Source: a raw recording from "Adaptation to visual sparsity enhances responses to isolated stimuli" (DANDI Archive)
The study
The authors image genetically targeted neurons of the optic lobe in living, head-fixed flies viewing light and dark patterns. They ask how ON (brightening) and OFF (darkening) pathways adapt to stimulus sparsity: whether contrast changes are rare and isolated or dense. The optic lobe is built of repeating columns, neighbours serving neighbouring points of the visual field.

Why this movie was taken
It is one of many recordings covering several cell types; nobody chose it for what it shows, and it may be uneventful. L3 lamina neurons, postsynaptic to photoreceptors, express GCaMP6f (brighter = more calcium) in a female aged 2-7 days. One optical plane. Top: fluorescence. Bottom: difference from each pixel's median in the clip (grey none, white brighter, black dimmer). The clip is 59.69 s, starting 8.2 min into a 15 min recording; 195 frames, each averaging 4 raw frames, about 0.31 s apart at the stated 13 frames/s (the file also carries a conflicting 3). Stimulus identity and times, scale and orientation are not recorded. Background was subtracted per frame and images smoothed; fast events are blurred. Speckle is photon noise; paired black and white edges may be tissue motion, faint stripes stray stimulus light. No bleaching correction.

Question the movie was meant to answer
Does calcium in L3 neurons change during visual stimulation, and if so where, when and in which direction?

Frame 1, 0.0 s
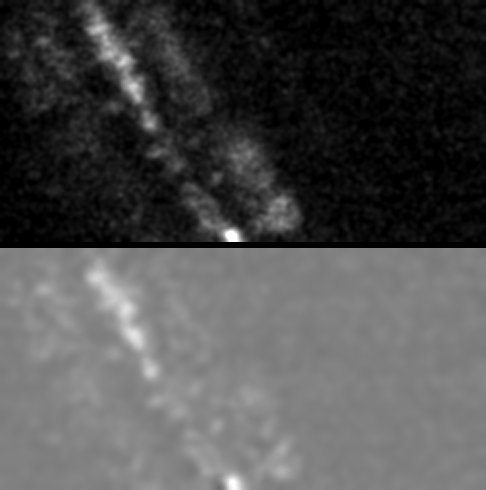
L3 neurons carry photoreceptor signals from the lamina into the medulla, where each column's L3 axon ends in layer M3. From other work, photoreceptors release histamine in light, which opens chloride channels on L3 and hyperpolarizes it. Darkening relieves that inhibition, so L3 depolarizes and calcium enters its terminal, driving release onto medulla neurons such as Tm9, whose dendrites receive L3 synapses in M3 [PMC5854465]. L3 calcium is comparatively sustained, rising on OFF steps and most strongly in the dimmest light [PMC8967382], so GCaMP6f should brighten in dark and dim in light, column by column. The experiment asks how such signals behave when contrast changes are sparse or dense.

The beaded oblique band is probably a row of L3 terminals, each bead roughly one column. The fainter parallel band may be other L3 processes or terminals partly out of plane; this frame cannot settle it.

Calcium is already raised along the whole row. The brightest stretch stands at about 150 to 170% of its clip median, and the dimmer terminals farther along at about 150%, so their smaller absolute excess mostly reflects weaker fluorescence. The parallel band exceeds its median by only 15 to 30%. That fits columns viewing a dark region or having just seen darkening, but the stimulus is unknown, and early-frame brightness could include later bleaching or focus drift. The intense spot at the field's edge has a dark flank, suggesting tissue displacement.

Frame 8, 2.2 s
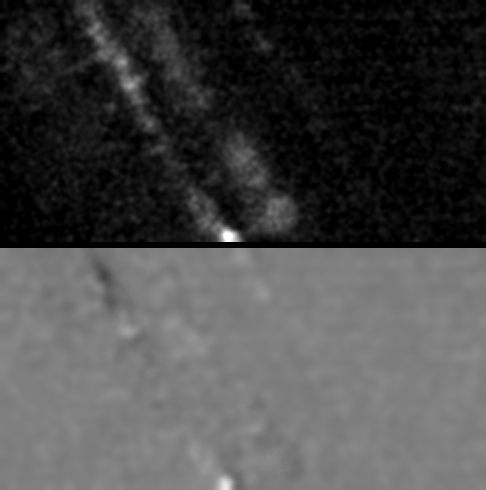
The L3 terminals along the brightest stretch gain calcium together, then lose it. GCaMP6f dips slightly at 0.6 s, peaks near 1.2 s at more than twice its clip median and falls within about a second to its median, with part of the stretch below it. Terminals farther along the row follow in step, from about 190% down to 110% of their median; they look weak mainly because they are dim. The parallel band changes by only about a fifth. The response is therefore shared along the row of terminals rather than confined to a few columns.

The rise fits darkening in those columns' view. The fall fits returning light: histamine hyperpolarizes L3, calcium entry slows, and pumps and buffers clear the rest. Without stimulus times, a decaying OFF response is equally possible. Bleaching, raised earlier, cannot explain a rise followed by so quick a fall.

The tissue also shifts late on: the row moves slightly sideways and faint structures appear beyond the parallel band. A focus change probably adds to the final dimming and the dark streak, so calcium below baseline is not established.

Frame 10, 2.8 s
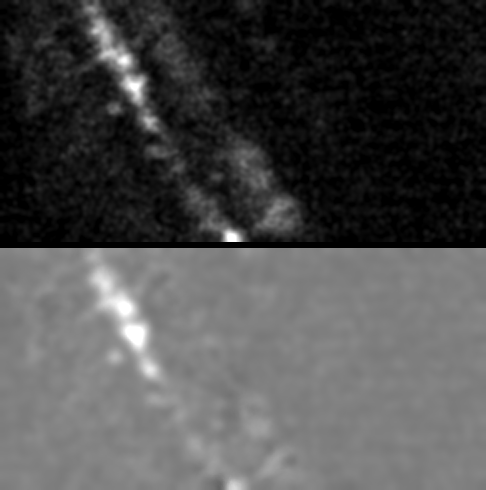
The same row of L3 terminals takes up calcium again, about a second and a half after its last peak, so their columns have probably seen another darkening that relieved histamine's inhibition. GCaMP6f climbs from near its clip median to 160 to 200% of it within 0.6 s. The terminals in the middle of the stretch stand out first, at 2.5 s, but those at its far end gain in the same two steps from a lower start, so no lag between columns is resolved and a moving edge is not needed.

The dimmer terminals farther along gain about 40% of their median, while the parallel band rises only about a tenth. That difference favours calcium entry into the terminals over drift, though spontaneous activity remains possible. Refocusing probably adds some of the brightening, since the faint structures beyond the band fade as the row returns. Two rises do not establish a rhythm, and this one may not have peaked.

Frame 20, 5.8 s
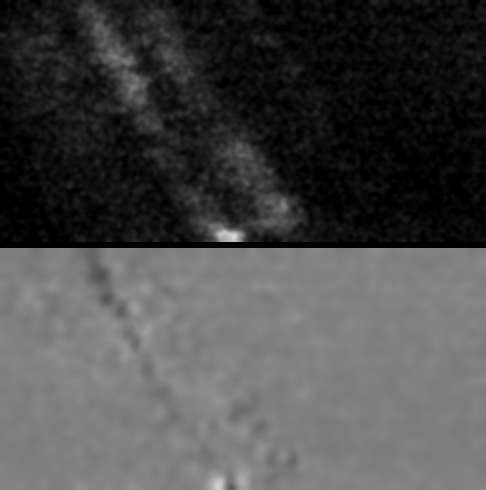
The responsive L3 terminals hold calcium high for about 1.5 s, then let it fall. From 2.8 to 4.3 s GCaMP6f stays well above its clip median, and the dimmer terminals farther along climb with it to about twice theirs by 4.3 s. This plateau fits L3's known sustained signalling, probably during lasting darkness in those columns' view, though repeated brief darkenings could look alike.

The terminals then drop near median at 4.9 s, recover to well above it at 5.2 s and fall to or below median by 5.8 s. Both low points come with blurred beads and a broadened spot at the field's edge, so tissue motion probably deepens them. The rebound at 5.2 s is probably more than refocusing: light summed across the whole width of the row rises by about half, while the parallel band gains only a few percent. A short new calcium entry, then a decline as returning light restores histamine inhibition, would fit. The earlier fall at 2.2 s came with a shift but with crisp beads, so it is the less blurred of these lows.

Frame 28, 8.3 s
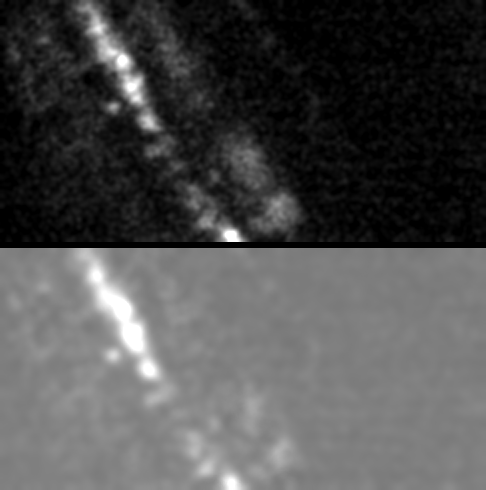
The L3 terminals make two short calcium rises and then a surge that matches the peaks at 1.2 and 4.3 s. At 6.2 s GCaMP6f lifts mainly in two middle terminals, sags at 6.5 s, lifts again along the stretch at 6.8 s and has largely faded by 7.1 s. Recovery from blur contributes to the first rise, but refocusing alone would not so clearly favour two terminals.

The surge is better evidence for calcium. Between 8.0 and 8.3 s the beads stay similarly sharp and move by less than a bead's width, yet the whole responsive stretch jumps to roughly 190 to 270% of its clip median. Fast, shared entry fits histamine's inhibition lifting across neighbouring columns, probably on darkening; spontaneous drive is not excluded. Terminals farther along rise by about half, and the parallel band by only a tenth. A small bead beside the row brightens too, perhaps a side branch of one L3 axon.

All parts of the stretch gain in the same steps, so the sequence gives no sign of a moving edge. The unequal intervals between rises still show no clear rhythm.

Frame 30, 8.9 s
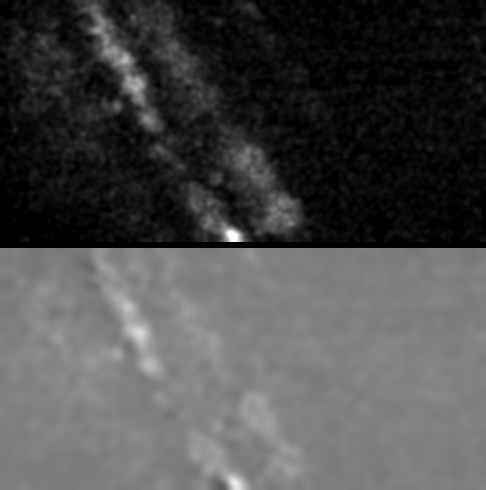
The L3 terminals clear most of their calcium surge almost as fast as they gained it, so entry probably stopped soon after 8.3 s. GCaMP6f drops sharply by 8.6 s across the whole responsive stretch while the beads hold position, making this the cleanest decline so far. Its speed is close to the sensor's own decay, so the underlying calcium may have fallen faster. Returning light restoring histamine's inhibition would do this; so would a transient response adapting. Unlike the earlier 1.5 s plateau, this surge is brief, perhaps because the darkening was shorter.

By 8.9 s the middle terminals still sit above their clip median, while the end of the stretch away from the weak responders is nearly back to it. A slight tissue shift, marked by dark flanks there and at the edge spot, makes that difference uncertain and may explain the parallel band's faint gain. The small side bead rises and falls with the row, supporting a shared L3 origin.

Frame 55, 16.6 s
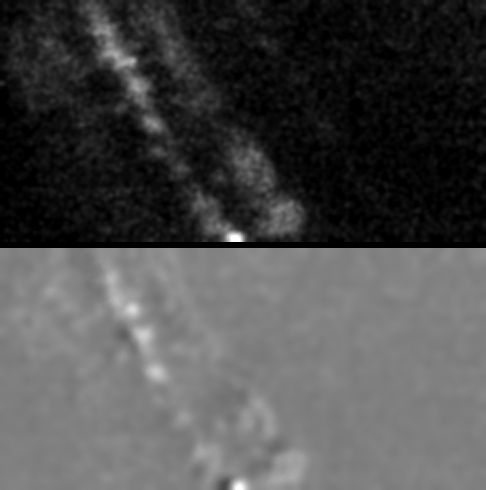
The L3 terminals pulse repeatedly, taking up calcium in separate bursts and clearing much of it between them. GCaMP6f climbs to about twice its clip median at 9.8 s and again at 11.1 s, sinks close to median by 12.0 s, then peaks at 13.8 and 15.4 s with a low near 14.8 s. The value at 10.2 s is the tail of the first burst. The dimmer terminals farther along pulse in the same steps, while the parallel band hovers 10 to 20% above its median, so this is not a field-wide brightness change. Repeated darkenings, each lifting histamine's inhibition, would probably drive such bursts; intervals of 1.2 to 2.8 s between the main peaks suggest no strict rhythm.

By 16.6 s calcium appears partly cleared, but the row has shifted sideways, leaving dark flanks, so motion may exaggerate the fall.

The faint structures beyond the parallel band are visible both near the lows and at 15.4 s, which weakens my earlier use of them as a sign of focus-related dimming. The repeated return to high levels also argues against bleaching dominating so far.

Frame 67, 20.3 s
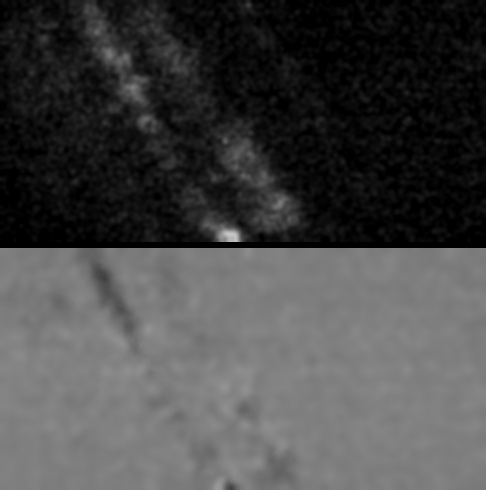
The L3 terminals take up calcium once more, hold it for about a second, and then lose it to the lowest level of this interval. By 17.2 s GCaMP6f has climbed steeply along the whole stretch, and it stays near 175% of its clip median until 18.2 s, with the dimmer terminals farther along at about 150%. This probably reflects darkening that again lifts histamine's inhibition. All parts of the stretch rise in the same step, so no moving edge is implied.

The signal halves by 18.5 s, partly because the row blurs and shifts. It then recovers in stages to about 150% at 19.4 s. That recovery is probably a new entry, since the parallel band barely brightens.

Fluorescence then falls in steps until the stretch lies at or below its median at 20.3 s. The parallel band loses about a quarter between 17.8 and 20.3 s, and the beads soften, so defocus contributes. The terminals lose more than half, so a real calcium low remains plausible, perhaps from returning light hyperpolarizing L3.

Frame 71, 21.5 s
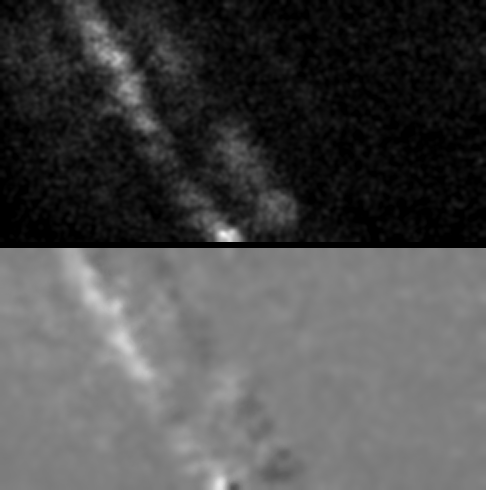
The L3 terminals refill with calcium from their low within about 0.6 s, then appear to dip and rise again. GCaMP6f returns to near its clip median at 20.6 s and stands well above it by 20.9 s, in the same neighbouring columns and the small side bead, while the parallel band barely follows. Sharper beads suggest that refocusing helps, but darkening that lifts histamine's inhibition probably drives much of the rise.

The dip at 21.2 s is less certain, because the row slides sideways and leaves paired dark and bright edges. The rise at 21.5 s is better evidence for calcium entry: the edge spot and parallel band show a similar displacement in both frames, yet the responsive terminals brighten along the whole stretch. A focus change remains possible. If both rises are real, these columns perhaps saw two darkenings in quick succession, or one sustained response was interrupted only by motion. The weak terminals' faint gain is confounded by the shift.

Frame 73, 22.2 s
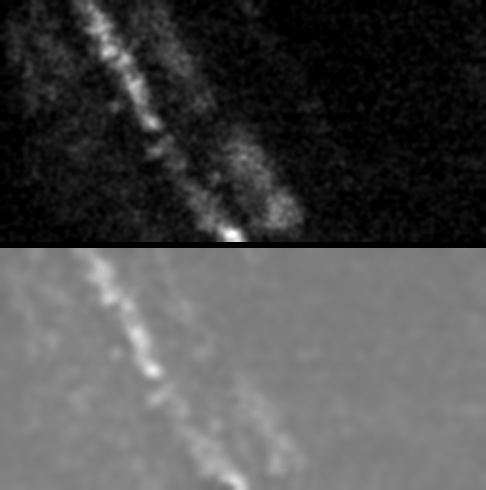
The L3 terminals lose a little of their calcium, then regain it within about 0.3 s, this time with clear increases across the wider L3 population. At 21.8 s the row is back near its usual position with sharper beads, and GCaMP6f still sits well above its clip median, only about a tenth lower than at 21.5 s; the terminal nearest the dim responders stays highest.

By 22.2 s the whole responsive stretch brightens by about a fifth with little displacement and no dark flanks. Terminals farther along gain by more than a third of their level, and the small side bead and the parallel band rise too. A darkening reaching more columns could lift histamine's inhibition this broadly. However, the parallel band gains nearly as much in proportion as the responsive stretch, so refocusing or tissue movement probably accounts for a good part of the shared gain. Calcium entry may be added on top, although one frame cannot separate the two.

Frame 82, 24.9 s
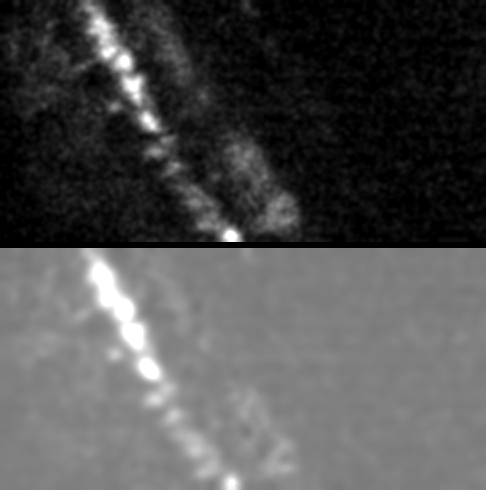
The L3 terminals hover at moderately raised calcium, then load up strongly twice, the second time to the highest level so far. GCaMP6f sags slightly by 22.8 s, lifts briefly at 23.1 s and stands about 45% above its clip median at 23.4 s, when softened beads suggest defocus contributes. By 24.0 s the whole responsive stretch is at more than twice median. It partly clears by 24.3 s, then climbs in two steps to 220 to 320% at 24.9 s.

The last step is good evidence for calcium entry: the beads were already distinct at 24.6 s and the row barely moves, yet the terminals brighten sharply while the parallel band does not. The step before it is less secure, because the parallel band brightens by about a quarter too. Two darkenings close together, each lifting histamine's inhibition, would explain the pair, though spontaneous activity could too.

The dimmer terminals farther along reach about 190 and 230% of their median at the two peaks, and the side bead joins, so these columns share the drive with fractional gains close to those of the bright stretch.

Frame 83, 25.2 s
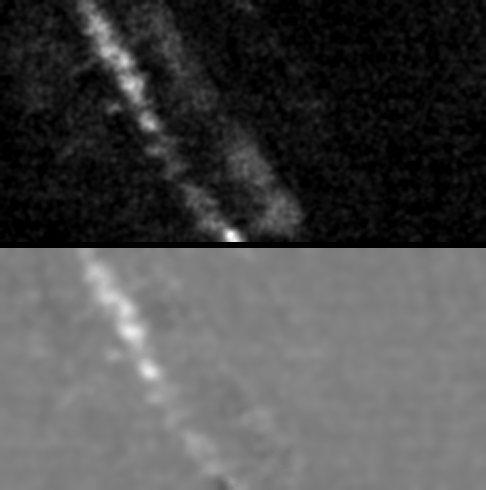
The L3 terminals shed much of their calcium surge within a single 0.3 s step, so entry probably slowed soon after the peak, as at 8.6 s. GCaMP6f falls along the whole responsive stretch and in the small side bead, yet these columns remain about 50 to 95% above their clip median. Light returning to their view, with histamine closing down entry again, would explain this; so would a transient OFF response decaying during continued darkness.

The loss is proportional along the stretch: near and far terminals each give up close to 60% of their excess. The terminals nearest the dim responders still look brightest relative to their median only because they had risen most. The dimmer terminals farther along drop similarly, so clearance gives no sign of differing between columns here.

Some of the drop is probably optical: the beads soften, the edge spot gains a dark flank, and the parallel band loses about a fifth. That is much less than the loss in the responsive columns, so tissue motion alone poorly explains it.

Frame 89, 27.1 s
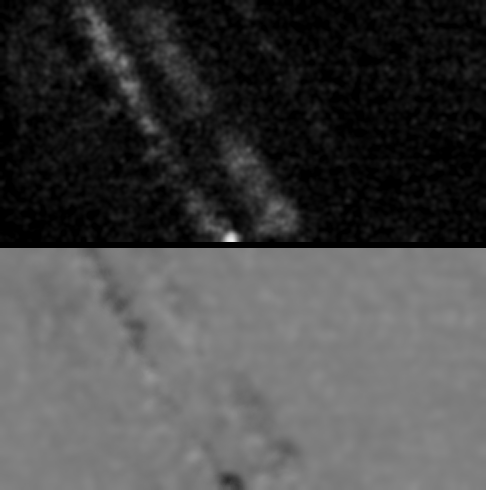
The L3 terminals keep calcium raised for about another 1.6 s, with one fresh surge, then drop abruptly to or below their clip median. GCaMP6f sags at 25.5 to 25.8 s, then jumps along the whole responsive stretch and in the small side bead at 26.2 s. The dimmer terminals farther along gain in proportion and the parallel band hardly at all, so calcium entry is likely, probably another darkening lifting histamine's inhibition. Calcium then partly clears and recovers slightly by 26.8 s, never having reached median, so entry after 24.9 s slowed rather than stopped.

The fall by 27.1 s is large for one 0.3 s step, given the sensor's own decay. The row and parallel band shift sideways, and the edge spot darkens, so motion or defocus probably exaggerates it. Still, the responsive terminals lose more than 40% of their signal against about a tenth for the parallel band, which fits a real decline, perhaps on returning light. The terminal nearest the dim responders ends near its median but has lost about half its signal, so it empties with the rest.

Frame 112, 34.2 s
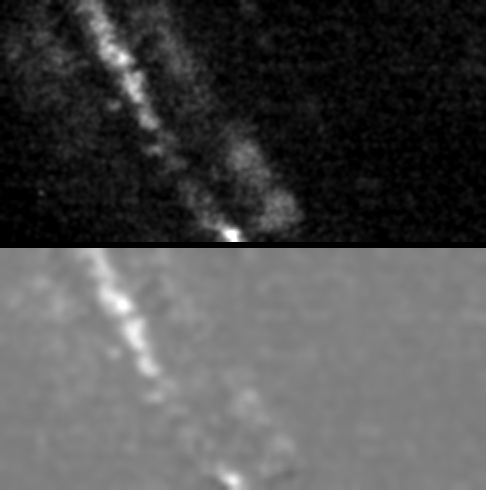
The L3 terminals drop out of their busy regime: after 27.1 s calcium falls to about half its clip median and stays low until almost 34 s, broken by one short rise. GCaMP6f sinks to 50% of median near 28.6 s, reaches slightly above median for a single moment at 29.8 s, then falls to 40% at 31.4 s and creeps back to median by 33.8 s. The low probably reflects lighter or less often darkened columns, with histamine holding L3 hyperpolarized. The parallel band dims too, to about three quarters of its median, and the row is displaced at the deepest point, so motion and defocus add to it without explaining it. This strengthens the 27.1 s fall as real.

Because these terminals are so often active, their median is probably above resting calcium and is not a baseline.

At 34.2 s the whole responsive stretch and side bead jump to about 175% of median in one step, with a smaller gain farther along, consistent with darkening restoring calcium entry. The parallel band is equally bright just before and during the jump, so refocusing explains little of it. Recovery to such levels again argues against dominant bleaching.

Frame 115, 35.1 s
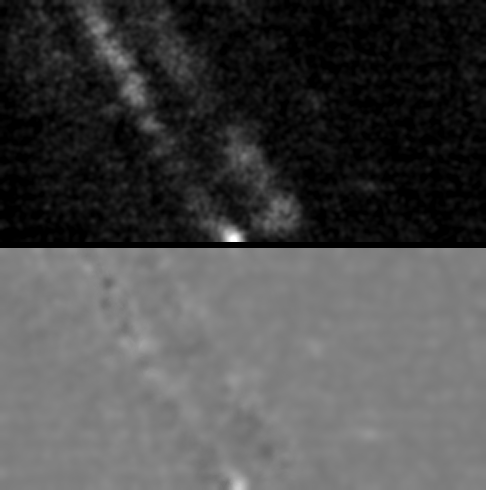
The L3 terminals hold their calcium for about 0.3 s, then lose nearly all of the excess over the next two steps. GCaMP6f stays high along the whole responsive stretch and in the small side bead at 34.5 s, falls steeply by 34.8 s and is near its clip median by 35.1 s. Entry probably slowed soon after 34.5 s, either because returning light restored histamine's inhibition or because a transient OFF response decayed. The median is not rest, so some calcium influx may continue.

At 34.8 s the middle terminals and those nearest the dim responders stand 30 to 55% above median and the far end about 20%, much the same ranking as at the peak. One shared signal of differing size along the row explains that better than different clearance in different columns. The parallel band loses only about a tenth while the responsive stretch loses more than a third, so blur alone poorly explains the loss.

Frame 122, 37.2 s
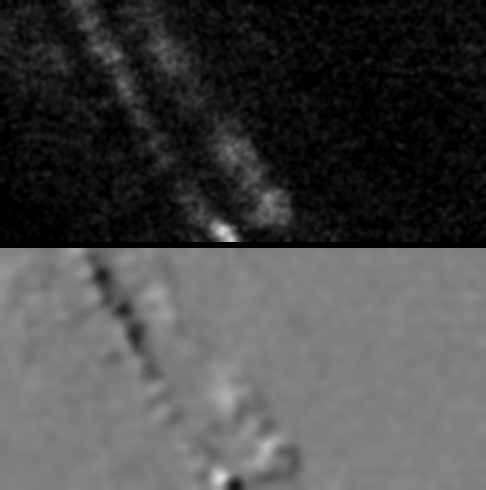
The L3 terminals pause near an intermediate calcium level, then empty to one of their deeper lows. After a small gain at 35.4 s, mainly in the terminals nearest the dim responders, GCaMP6f hovers around its clip median until 36.3 s. The gain is brief and the tissue shifts just afterwards, so a new response is uncertain. The decline starts at 36.6 s, is steep by 36.9 s and persists at 37.2 s at about 60% of median along the whole responsive stretch, with a matching loss in the side bead.

The row has moved sideways, exaggerating the dark track, but no bright flank of comparable strength replaces the lost signal. The terminals also now look no brighter than the parallel band, which has kept its fluorescence. Calcium entry has therefore probably fallen in these columns, perhaps because light restored histamine's inhibition. Followed through the shift, the dimmer terminals farther along empty as well, to about 70 to 85% of their median, so the low is shared along the row.

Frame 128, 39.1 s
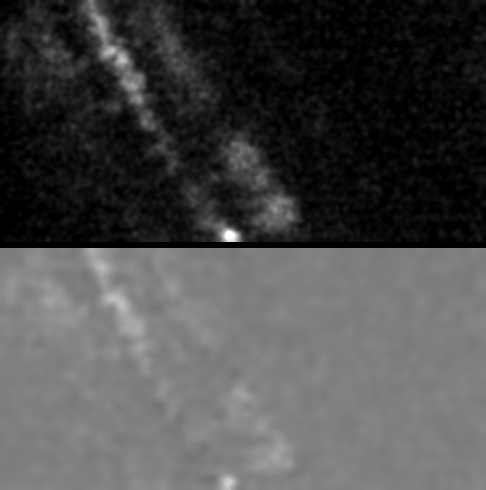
The L3 terminals stay low in calcium for another 0.6 s, then refill in two fast steps separated by a pause. At 37.8 s the responsive stretch is still at about half its clip median, although the displacement has gone and the parallel band is at its usual brightness. This strengthens the 37.2 s low as a real fall in calcium rather than mainly a shift. The dimmer terminals farther along are also low, at about 75 to 85% of their median, so they share the low less deeply.

GCaMP6f returns near median at 38.2 s, sags slightly at 38.5 s, and rises about 25% above median along the responsive stretch at 39.1 s. Darkening that lifts histamine's inhibition could drive each step, or the first could reflect inhibition easing as light adaptation proceeds.

The first step is the larger and more selective: the terminals gain about four fifths of their signal while the parallel band gains little. The final step is less selective, since the parallel band, the edge spot and the faint structures beyond the row also brighten. Refocusing therefore probably contributes, but the larger gain in the responsive columns still favours calcium entry.

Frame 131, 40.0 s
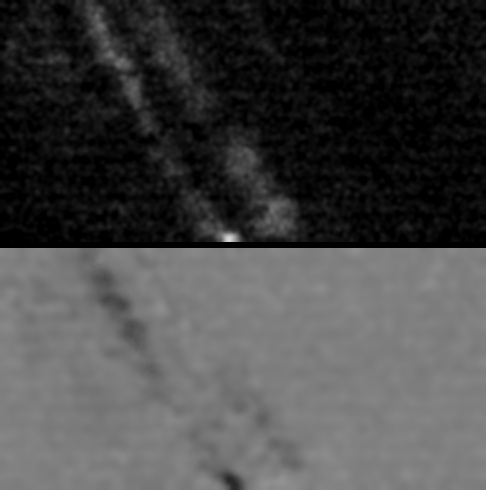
The L3 terminals lose the calcium they had just regained, sliding over three successive steps to another low. GCaMP6f is only slightly above its clip median at 39.4 s, slightly below it at 39.7 s and clearly below it along the whole responsive stretch at 40.0 s, with a faint loss in the side bead. Light probably returned to these columns' view, so histamine again held calcium entry down while pumps cleared the rest; decay of a transient OFF response could account for the early part.

The first step is the least secure, because the edge spot and parallel band lose their gains along with the terminals, which supports refocusing as part of the brief 39.1 s peak. The later loss is better evidence for falling calcium: the terminals dim further in place without a bright flank, while the parallel band loses only a little in patches. That patchy loss and the dimmer edge spot mean defocus may still deepen the low.

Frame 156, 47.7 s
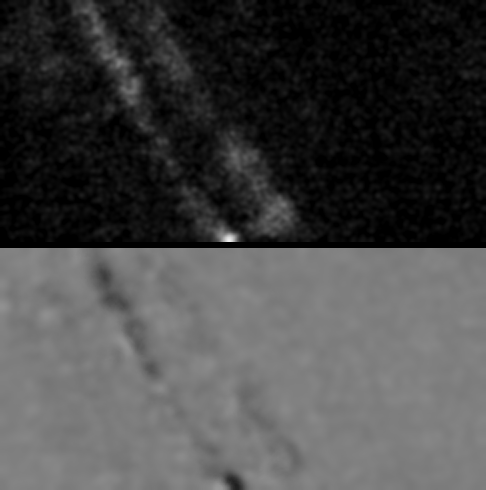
The L3 terminals stay mostly well below their clip median for almost eight seconds, with two isolated rises, so this low outlasts the 27 to 33 s quiet spell. GCaMP6f sinks to half of median by 41.2 s, flashes above it for one 0.3 s step at 41.8 s, mainly in the far end, and partly recovers around 43 s. It then falls to about 40% from 43.7 to 46.8 s and jumps to just above median at 47.4 s before dropping back at 47.7 s. Sustained light in these columns' view, with histamine holding L3 hyperpolarized, would explain the low, and brief darkenings the rises. Both rises coincide with the tissue slipping back towards its early position, so movement may create part of them.

From 42.5 to 43.1 s the far end lies closer to its median than the terminals nearest the dim responders, the opposite of the early surges, so the balance along the row is not a fixed column difference; the plane may have drifted.

The parallel band dims by about 30% in the deepest stretch and the row is displaced, so defocus contributes. The terminals lose roughly twice as much, which still favours a real calcium low.

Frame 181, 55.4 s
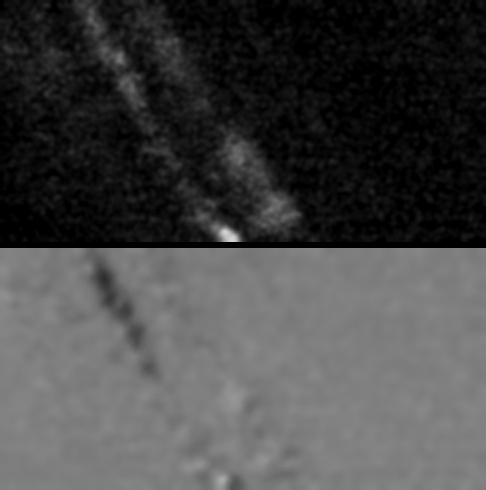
The L3 terminals only partly regain calcium and then sink to the deepest low yet. GCaMP6f in the responsive stretch climbs close to its clip median around 49.2 to 49.8 s, then falls to half of it by 51.1 s. It rebounds to about 90% for one step at 51.4 s and drops again by 52.0 s, staying low through 55.1 s. No rise in this interval carries the stretch as a whole above its median.

The 51.1 s low is convincing, because the row is not displaced and the parallel band keeps most of its brightness. The later low, deepest at 54.5 s at about a quarter of median, is partly optical: the row shifts sideways, its beads nearly vanish and the parallel band loses a third. At 55.4 s the parallel band and edge spot have recovered and the beads are distinct, yet the responsive terminals remain near 60% of median, so reduced calcium probably persists.

Sustained light keeping histamine's inhibition on, fewer darkenings or adapted responses could explain this quieter phase; without stimulus times they cannot be separated. The parallel band's recovery argues against uniform bleaching as the sole cause, but faster bleaching in the responsive terminals remains possible.

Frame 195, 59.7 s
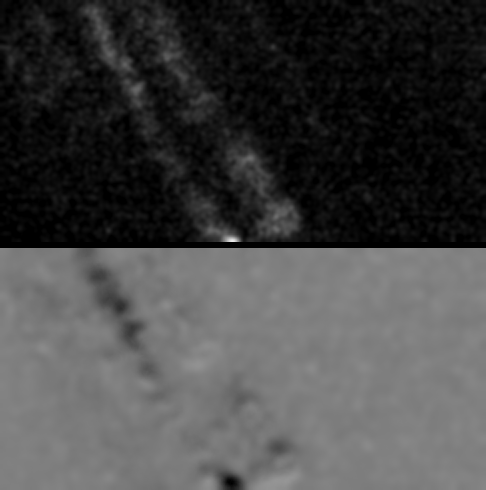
The L3 terminals still cycle their calcium, but from a lower level and with smaller rises than earlier. GCaMP6f stays low through 56.3 s, nears its clip median at 56.6 to 56.9 s, falls again by 57.5 s and then holds slightly above median for about a second, from 57.8 to 58.8 s. The 57.5 s low is convincing because the parallel band and edge spot stay near 90% of their medians while the responsive stretch is at about 55%. The next rise probably reflects darkening that eases histamine's inhibition, and the parallel band hardly changes across it, although the brighter edge spot allows some motion contribution. The terminal nearest the dim responders rises too, but stays at 70 to 80% of its median.

This recovery argues against irreversible bleaching as the main cause of the late lows, though bleaching, adaptation or a changed stimulus could all shrink the peaks.

The terminals slip below median from 59.1 s and are at about 55% by 59.7 s. The row is then hardly displaced sideways and its beads are dimmer, so this last low is probably mostly calcium. Overall, calcium rises and falls repeatedly along one row of terminals; without stimulus times, visual drive remains likely but unproven.

